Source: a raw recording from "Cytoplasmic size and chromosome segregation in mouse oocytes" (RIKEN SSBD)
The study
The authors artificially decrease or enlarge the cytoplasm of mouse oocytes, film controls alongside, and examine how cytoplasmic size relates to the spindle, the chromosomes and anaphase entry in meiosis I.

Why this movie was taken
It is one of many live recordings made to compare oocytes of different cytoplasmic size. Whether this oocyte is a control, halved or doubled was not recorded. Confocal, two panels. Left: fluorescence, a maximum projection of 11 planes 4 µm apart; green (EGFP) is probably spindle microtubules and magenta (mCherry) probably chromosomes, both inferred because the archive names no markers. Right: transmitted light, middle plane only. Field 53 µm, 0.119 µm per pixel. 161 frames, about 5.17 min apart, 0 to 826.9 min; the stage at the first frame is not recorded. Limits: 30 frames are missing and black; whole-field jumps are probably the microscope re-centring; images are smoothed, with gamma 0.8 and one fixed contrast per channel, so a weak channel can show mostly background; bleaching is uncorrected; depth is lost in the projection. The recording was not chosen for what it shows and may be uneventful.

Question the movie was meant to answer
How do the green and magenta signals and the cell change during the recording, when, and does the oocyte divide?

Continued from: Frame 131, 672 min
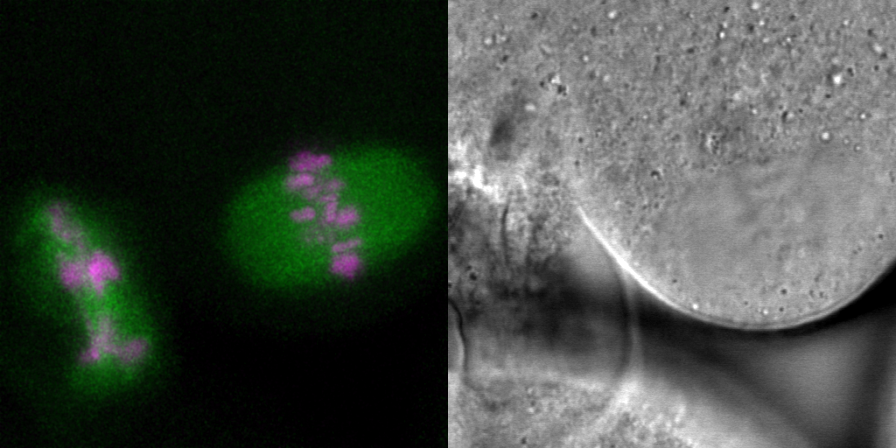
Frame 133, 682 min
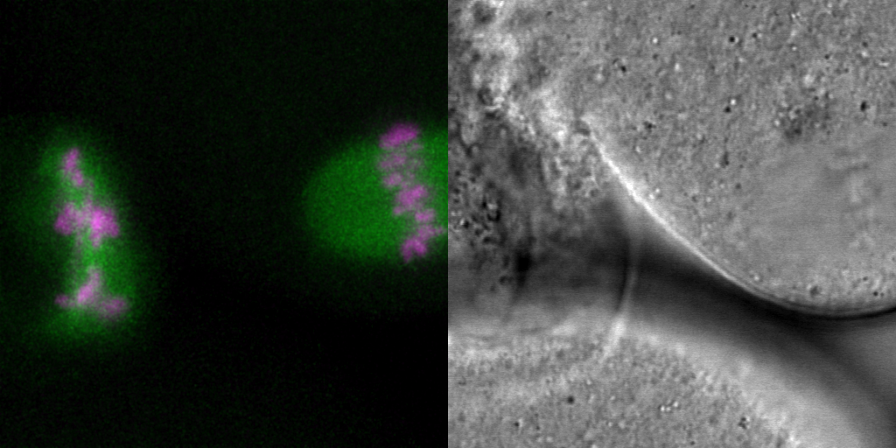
The oocyte holds metaphase II while its spindle and the polar body move farther apart. The dyads keep a single plate about 14 µm long and 5–6 µm thick, with no separating sets, and the visible spindle is still about 16 µm wide, although one end now lies outside the field. This stability fits the Emi2-mediated arrest known from other work, but ten minutes cannot establish arrest.

The chromosome sets go from about 29 to 38 µm apart. This is not anaphase sliding: they belong to different cells with no detectable microtubule link. The oocyte spindle keeps its roughly 4–5 µm gap from the cortex as its granule-free zone and the most convex cortex move with it, suggesting that actin still anchors it. The plate, the polar-body chromosomes and the line between them all turn by about 10°, so the pair has probably rolled, with tilt adding to the apparent separation. The flatter oocyte flank suggests some deformation too.

The polar-body clumps still span about 19 µm without a clear bipolar plate. The wider spacing fits completed abscission or a long tether.

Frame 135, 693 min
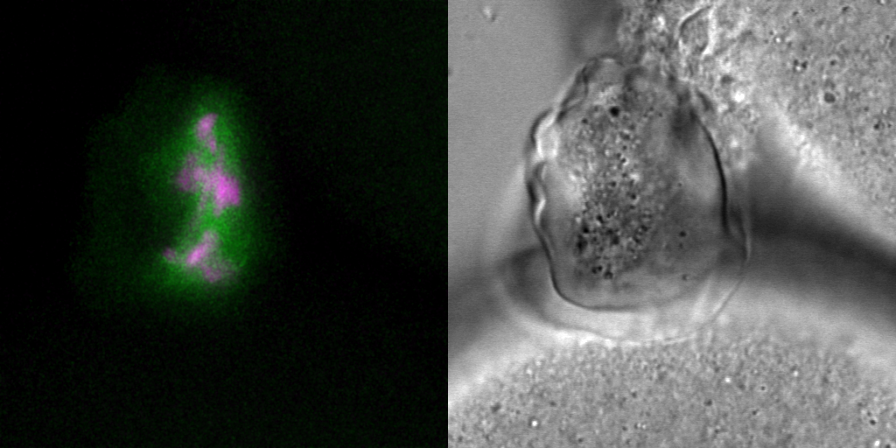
The oocyte's second-division state can no longer be followed, because the field re-centres on the polar body and leaves the oocyte's spindle outside it. When last seen at 687 min, that spindle was still beside its chromosome plate and roughly 4 µm farther from the polar-body chromosomes, so the rolling or deformation that separates the pair continued.

The polar body keeps its chromosomes condensed but unaligned. The same three clumps still span about 19–20 µm with almost unchanged shape, arguing against anaphase or continued congression; M-phase may persist there without a working bipolar spindle. Microtubule signal is strongest beside the clumps on the oocyte-facing side, largely where granules are sparse, while a weaker haze, probably unpolymerised tubulin, fills the cell.

Its cortex is now in focus, enclosing about 30 by 24 µm, wavy on the side away from the oocyte. A thin second outline lies about 4 µm outside, perhaps a clear bleb, membrane at another depth or zona. Abscission remains unproven.

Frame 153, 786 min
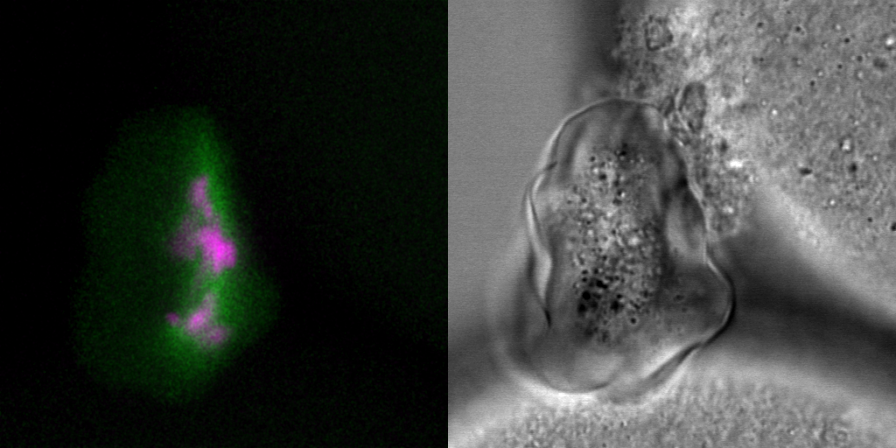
The polar body remains in an apparently stalled, M-phase-like state, while its cortex reshapes around it. Its three chromosome clumps keep their shape and 20 µm span, so about 90 minutes pass without congression, separation or visible decondensation. Early degeneration could also leave static clumps, but the cell shows no fragmentation.

The microtubule signal around the clumps weakens, leaving a brighter strip along the oocyte-facing flank, while the haze in the rest of the cell holds steady. Polymer is probably being lost or rearranged, because bleaching alone should have dimmed the haze as well.

The polar body lengthens by about 5 µm, its hazy body going from about 29 to 34 µm, while narrowing slightly and, after 708 min, hardly changing its projected area: a change of shape rather than growth. A lobe pushes into the gap between the large neighbouring cells by 708–724 min and persists, whereas ordinary blebs usually retract within minutes. Granules stay mostly in a central column, so probably clear cytoplasm fills the lobe, although rolling may expose more of it. The outer line I noted at 693 min is therefore probably the polar body's own membrane, not zona.

The oocyte spindle stays out of view, and abscission remains unproven.

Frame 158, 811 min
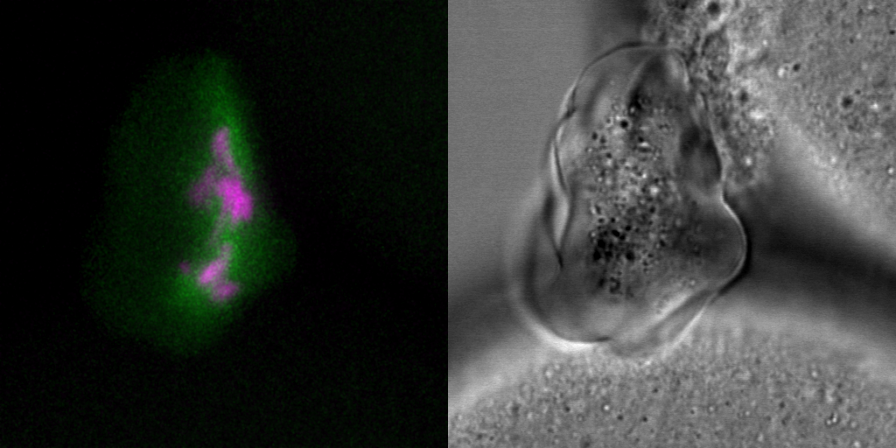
The polar body remains stalled: over another 25 minutes its condensed chromosomes neither align, separate nor visibly decondense. The three clumps keep their shapes and roughly 20 µm span, with a thin connection still visible between the upper and lower groups. The microtubule haze and brighter flank strip also persist, with no bipolar spindle, so the earlier weakening does not clearly continue.

The lobe between the neighbouring cells neither retracts nor visibly extends, but its tip rounds slightly and its indented base sits where the neighbouring cell's granular edge ends. Its persistence for over 85 minutes makes a transient bleb less likely; cytoplasmic pressure and confinement by neighbours probably hold this shape, though small focus changes may affect the contour. Granules keep shifting within the central column, and the cortex remains continuous without fragmentation, so no breakdown is evident, although early degeneration cannot be excluded. The oocyte spindle remains out of view, and abscission is unproven.

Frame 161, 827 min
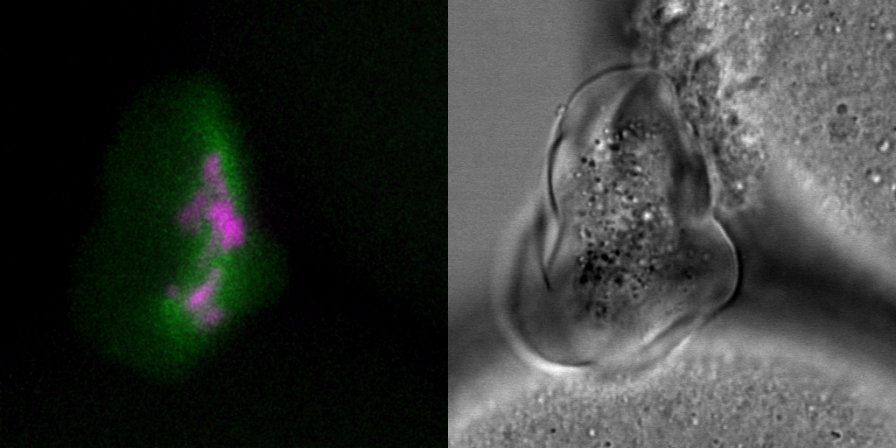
The polar body ends the recording stalled: its three chromosome clumps stay condensed, keep their 20 µm span and gain no bipolar spindle. The faint haze and the strip along the oocyte-facing flank also persist. The polar body and its neighbours shift together by about 3 µm, probably field drift rather than migration.

Its cortex still reshapes slowly. The crease opposite the lobe sharpens as the upper part narrows slightly, while a few granules appear inside the lobe, probably carried by cytoplasmic movement, though a focus change could expose both. The cell shows no fragmentation.

Overall, the oocyte does divide. It leaves prophase arrest at 83–93 min, starts anaphase I at 460–465 min, extrudes a large polar body, and rebuilds a spindle without an interphase, forming a metaphase II plate by about 651 min. It goes out of view after 687 min, so its sustained arrest, complete abscission and the influence of cytoplasmic size remain untested here.

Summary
The oocyte completes one highly asymmetric division, then prepares a second without an interphase. It begins with an intact germinal vesicle, which breaks down between 83 and 93 min, presumably as Cdk1 activity rises. Microtubules appear among the chromatin by about 103 min, and condensed bivalents become enmeshed in a mass that peaks near 39–40 µm long at about 210 min. They then encircle the spindle core, probably as the spindle tips end-on, and by 439 min probably form a plate seen nearly face-on. Anaphase I starts between 460 and 465 min, as expected when APC/C activates separase and homologues part. Two cortical bulges appear in turn; the spindle axis swings round during late anaphase, and the second bulge becomes the polar body. A furrow squeezes the midzone from about 496 min, leaving a roughly 4 µm microtubule bridge by 548 min that bends and lengthens as it thins. The polar body is about 30 µm across. The oocyte's chromosomes loosen by 579 min, new spindle microtubules surround them by 594 min, and a metaphase II plate forms by about 651 min. The polar body's chromosomes stay condensed without forming a bipolar plate to 827 min.

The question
The movie answers this partly, though the division itself is clear. The probable microtubule signal is almost absent at 0 min, fills an elongated spindle mass by 129–233 min, narrows to a bridge at 548 min and forms a new spindle by 594 min. The probable chromosome signal goes from a nucleolar rim to about 20 bivalents, then two sets, then a plate. The 460 and 465 min frames bracket anaphase; 496–548 min shows furrowing and polar-body formation. Abscission is never proven, and the oocyte's spindle is out of view after 687 min. Unknown oocyte size and condition leave the effect of cytoplasmic volume untested.

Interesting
1. The spindle may divide while lying nearly parallel to the cortex, then rotate: two bulges form, one shrinks, and the axis turns about 35° by 496 min as a one-sided cleft appears. This resembles the rotation described for mouse meiosis II (PMC8448345); in meiosis I most spindles enter anaphase perpendicular, but near, oblique ones furrow on one side (PMC6168559). Confidence is moderate to low, because the cell may roll. Three-dimensional imaging with cortical landmarks, F-actin and myosin labels, and local myosin inhibition could test it.

2. The polar body keeps condensed chromosomes for over four hours after the first division without a bipolar plate. In another oocyte of this dataset, the polar body instead elongated and parted its chromosomes into two groups within about three hours of anaphase I, so such a stall is not inevitable. This one may retain M-phase activity but lack adequate spindle organization, or be degenerating. The stall is clear from 693 min, its cause uncertain. Cdk1 and Emi2 reporters, pole markers and a viability dye could separate these.

3. The polar body is large, about 30 µm across against roughly 22 µm in the other oocyte, and its cortex folds repeatedly, later holding a lobe for about 100 minutes. Limited spindle migration or an oblique spindle could enlarge it, and neighbours that it touches with no visible zona between could shape it. The reshaping is clear, the causes speculative. Volume measurements across size groups and imaging isolated oocytes with myosin inhibition would test this.

